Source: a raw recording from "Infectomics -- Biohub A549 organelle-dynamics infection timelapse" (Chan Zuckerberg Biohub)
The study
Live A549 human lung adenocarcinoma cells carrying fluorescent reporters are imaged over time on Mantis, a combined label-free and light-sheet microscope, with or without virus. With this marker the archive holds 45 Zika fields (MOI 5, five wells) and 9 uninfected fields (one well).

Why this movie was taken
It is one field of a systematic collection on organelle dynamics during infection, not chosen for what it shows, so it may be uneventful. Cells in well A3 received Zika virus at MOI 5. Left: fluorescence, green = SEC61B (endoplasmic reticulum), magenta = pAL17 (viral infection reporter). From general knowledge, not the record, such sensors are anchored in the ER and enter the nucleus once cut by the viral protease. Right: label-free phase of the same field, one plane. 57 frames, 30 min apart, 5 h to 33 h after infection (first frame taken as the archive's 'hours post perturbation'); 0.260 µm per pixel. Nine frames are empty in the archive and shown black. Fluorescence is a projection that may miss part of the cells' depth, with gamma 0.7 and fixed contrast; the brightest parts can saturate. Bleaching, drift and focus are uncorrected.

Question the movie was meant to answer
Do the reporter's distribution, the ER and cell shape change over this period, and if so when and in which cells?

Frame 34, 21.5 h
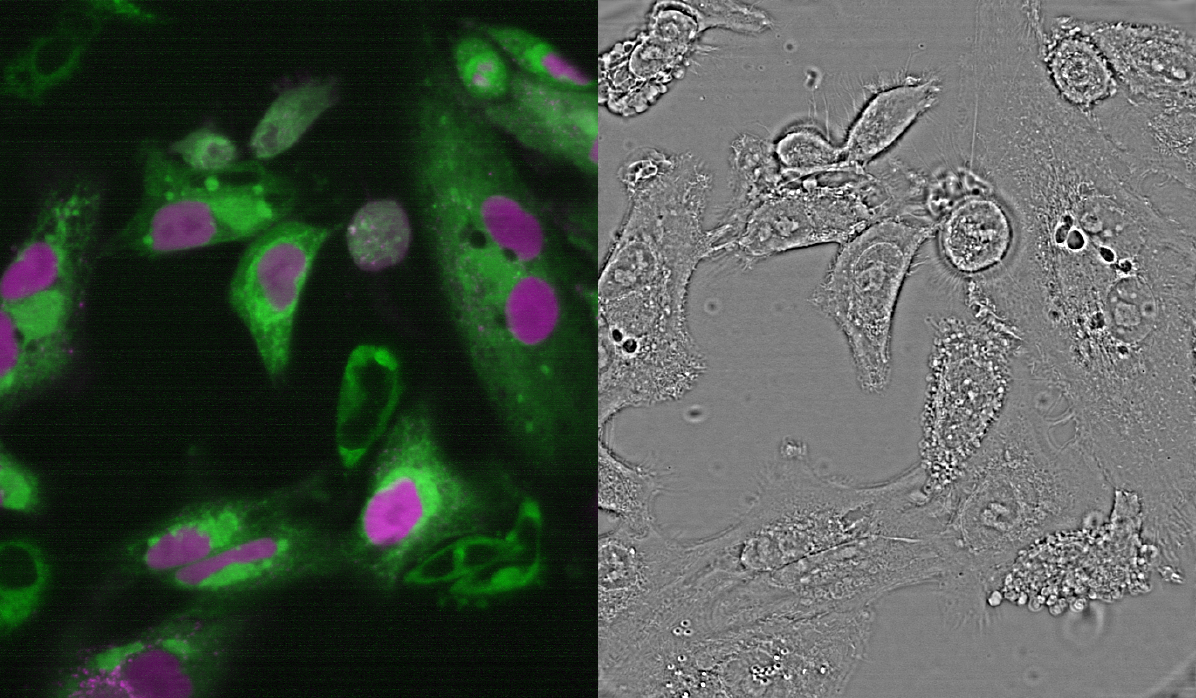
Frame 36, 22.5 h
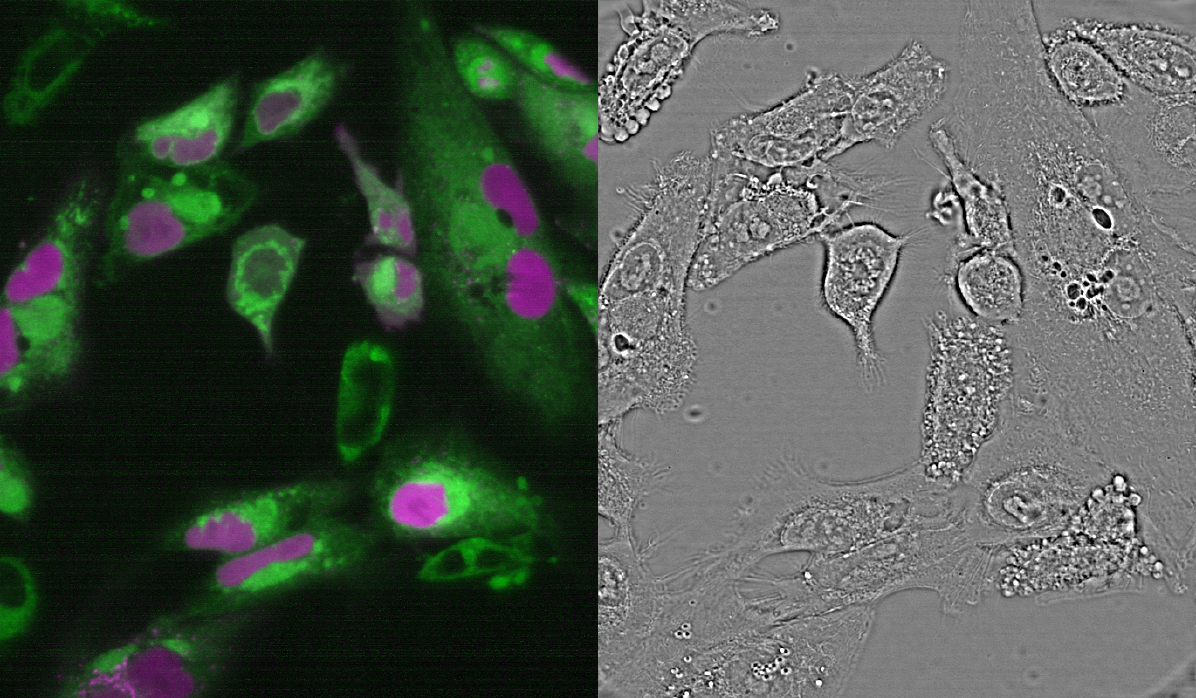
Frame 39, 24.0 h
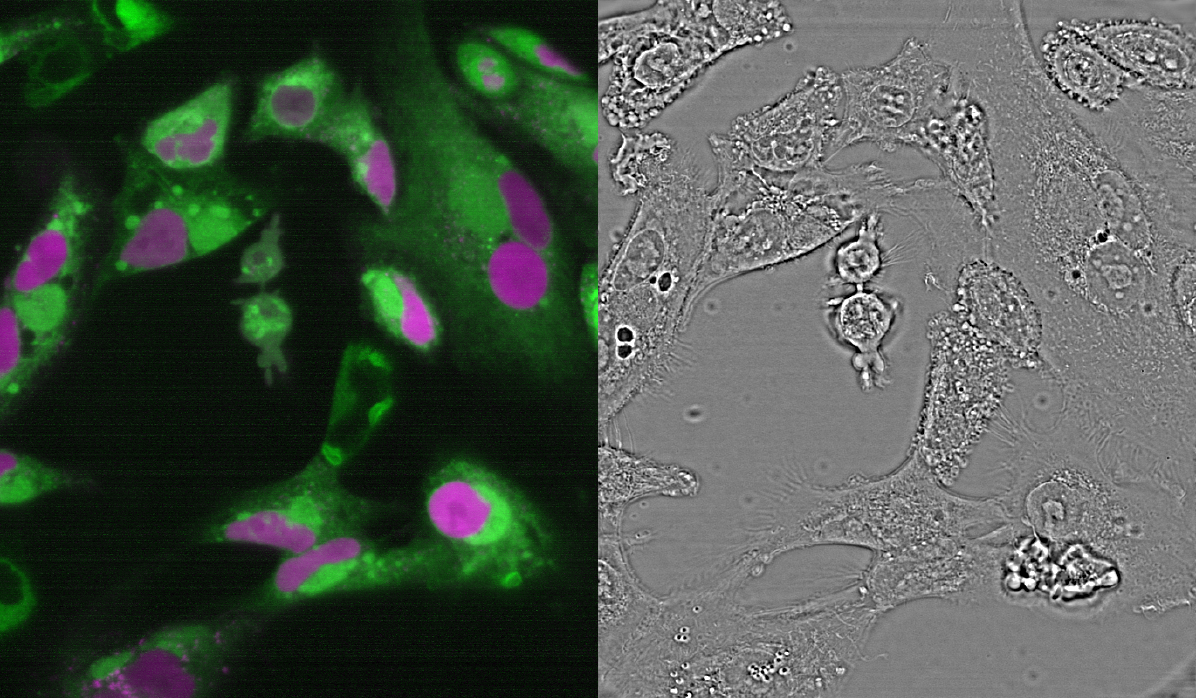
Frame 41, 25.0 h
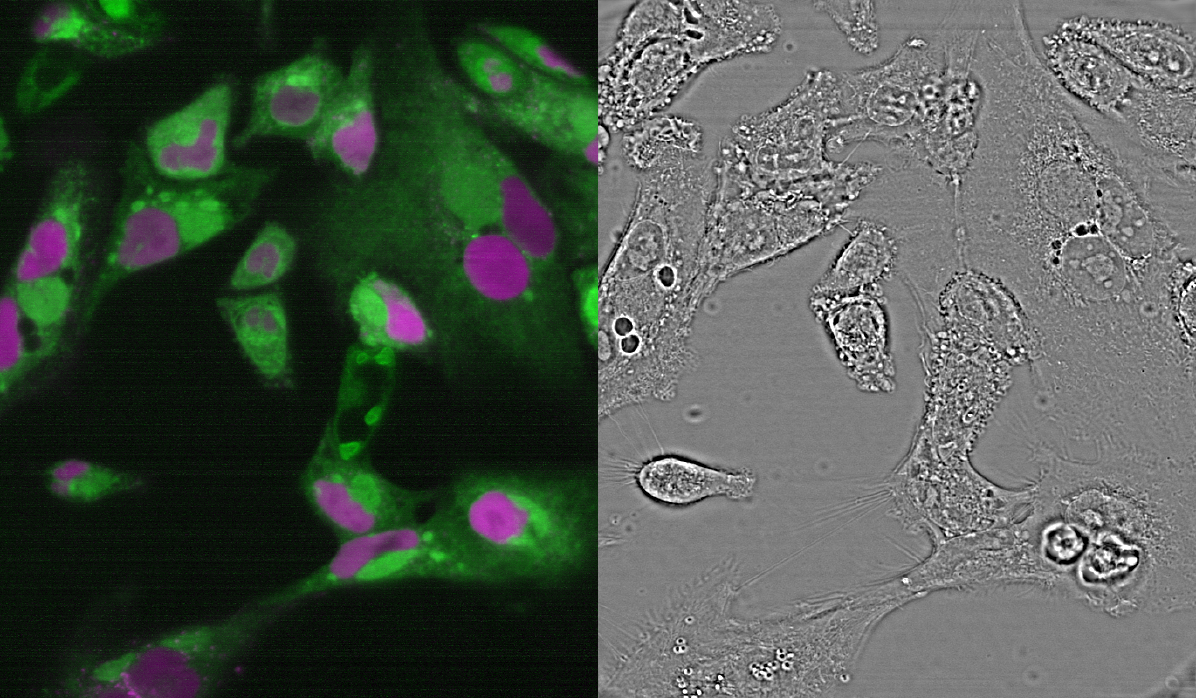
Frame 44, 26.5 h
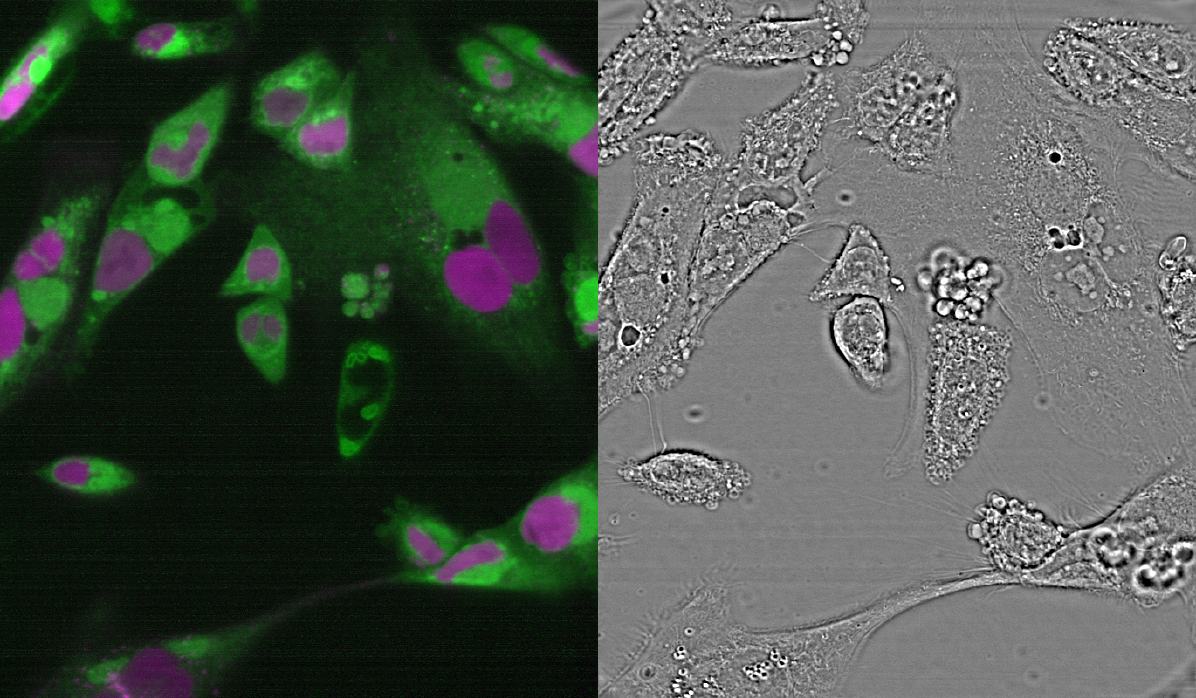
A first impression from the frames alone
Sister cells rebuild unequal ER masses after one mitosis and meet opposite fates. Seen: the mother's dense juxtanuclear SEC61B mass disperses when she rounds (21.0-21.5 h). By 22.5 h the lower daughter already has a large SEC61B mass against its nucleus, while the upper has a thin process and no comparable mass. Following position through 23, 24, 25 and 25.5 h, the lower daughter is the cell that dies by 26.5 h. The upper joins the top group and can be followed alive for hours after its sister's death, probably to the end. The notes recorded the division and the death but did not connect them. Inference: a replication-type ER compartment, or the factors that nucleate it, may be shared unequally at division, and the heavier load could bring death about 4 h later. This is one pair, and chance remains possible.

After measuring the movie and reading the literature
Dividing infected cell gives daughters unequal ER masses
When one Zika-infected lung cell divided, one daughter held most of the densest internal-membrane material and died about four hours later while its sister lived on, but in only one of four sister pairs whose fates could be followed did the heavier daughter die and the lighter survive.

The test that matters most for this finding came out against it. If the heavier ER load brings death, the heavier sister should die first in other pairs. Of four pairs in this movie whose fates can be judged, one shows the heavier dying and the lighter living. In two, both lived to 33 h, one of them with a clear mass in the heavier sister for over 11 h. In the fourth both died within hours, the mass-richer perhaps first. A fifth pair, in B4, cannot be judged because the heavier cell leaves the field.

What is seen is sound. The mother of the pair, with bright nuclear reporter and a dense SEC61B mass, divides at about 21-22 h. The lower daughter breaks up at 26.5 h and the upper is alive at 33 h, followed in every frame and at first joined by a tether. Signal above a high threshold is 5.1 times greater in the lower daughter at first separation and about twice at 26 h. That number needs care. At a lower threshold the areas are 112 and 97 µm², and total ER differs only 1.2-fold at that frame and 1.8-fold half an hour later. In another pair a similar ratio reversed within 1.5 h.

Uninfected divisions, two measured, also share ER somewhat unequally (1.04-1.43-fold in total), but hold almost nothing above twice the median, where both infected pairs with a mass hold plenty. So the dense body goes with infection; unequal sharing as such does not.

'Disperses and rebuilds' may come from the projection. The mass is still present after the reporter spills from the nucleus, then it disappears for two frames together with most of the cell's signal in both channels. Carried through or rebuilt cannot be told apart.

The mass matches the perinuclear ZIKV replication compartments of PMC10754076 in place and size, 50-300 µm², but no viral protein was stained. Passing a compact body to one daughter is known for aggresomes (PMC1750924). In infected A549 cells more than half die within 16 h of reporter entry (PMC5850402), so one death at this time needs no special cause; the dying sister also had more nuclear reporter.

What is left as possibly new is that infected sisters can start with unequal dense ER, clear in two pairs. Not found in five searches, nor in the record. Full-depth volumes and counts over all 54 fields would decide.

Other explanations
1. Rebuilding, faster in one sister. For: mass invisible at frames 34-35. Against: the whole cell dims then in both channels, so invisibility says little. About 0.45.

2. Projection. Signal outside the imaged depth could have produced the 'dispersal' (likely) and could inflate the first ratio, since daughters are still rounding out. It is unlikely to make the whole inequality, which lasts eight frames while the cells flatten. About 0.1 for the whole effect.

3. Ordinary inequality of sisters. For: uninfected pairs differ in total SEC61B by 1.04-1.43x, and at 1.5x median by as much as 155k v 20k (manual circles, some neighbour signal). Against: above 2x median almost nothing is present in uninfected pairs, and the pair here reaches 1.9-2.0x in total at frames 37-38. Ratio alone is therefore not virus-specific; the dense body is. About 0.25.

4. Chance timing of death. For: in ZIKV-infected A549 cells more than half die within 16 h of nuclear reporter entry; many cells die in these movies; 3 of 4 pairs do not show opposite fates. About 0.65 for the death.

5. General viral load rather than ER mass. For: higher nuclear pAL17 in the dying sister. Its nucleus is also more compact at some frames. Not separable. About 0.2 for the death.

6. Contact with the SEC61B-rich neighbour. Untested; about 0.05.

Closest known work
Nearest for the mass: PMC10754076 (opened; opening part read; word search for mitosis, mitotic, cell division, daughter, apopto found no match). Same: ZIKV concentrates ER into perinuclear bodies of 50-300 µm². Differs: HeLa, no division in what I read.

Nearest for the sharing: PMC1750924 (opened at passages). Same: a compact juxtanuclear body goes through normal mitosis and only one daughter inherits it, by time-lapse. Differs: misfolded protein tied to one spindle pole, no virus, no ER mass.

PMC5850402 (opened at passages): ZIKV reporter in A549 with death times; mitosis named as a possible use. Differs: no sister pairs in the passages.

PMC9640912 (opened at passages): DENV reporter with ER marker, perinuclear ER signal rises with infection. Differs: no daughter result in the passages.

PMC5180086 (not opened; abstract): ZIKV, abnormal mitosis and apoptosis in neural progenitors.

PMC12706016 (not opened; abstract): unequal mitochondria predict sister fate; no virus.

Left as new: unequal dense ER between sisters of an infected cell, 2 pairs clearly (this and B4), unproven as viral compartment.

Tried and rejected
Automatic search for round mitotic cells: a check too weak, a check returned nothing, a check found three of the four known divisions of the main movie but missed B4 divisions seen by eye; its near-empty counts are not evidence. Daughter rows of a check used wrong seeds and are discarded (repeated). B4 division of frames 21-23 as a fate test: heavier daughter leaves the field after frame 36. Two earlier B4 divisions (near frames 10 and 12) precede a large mass. Frame-57 value for the top pair (113k v 254k) is not used because neighbours adjoin it. In the control the circles cut some daughters and include nearby signal, so totals are rough. Searches in checks found no report of unequal inheritance of a flavivirus compartment; open titles and abstracts only. Not done: all 54 fields, full-depth volumes, viral stain.

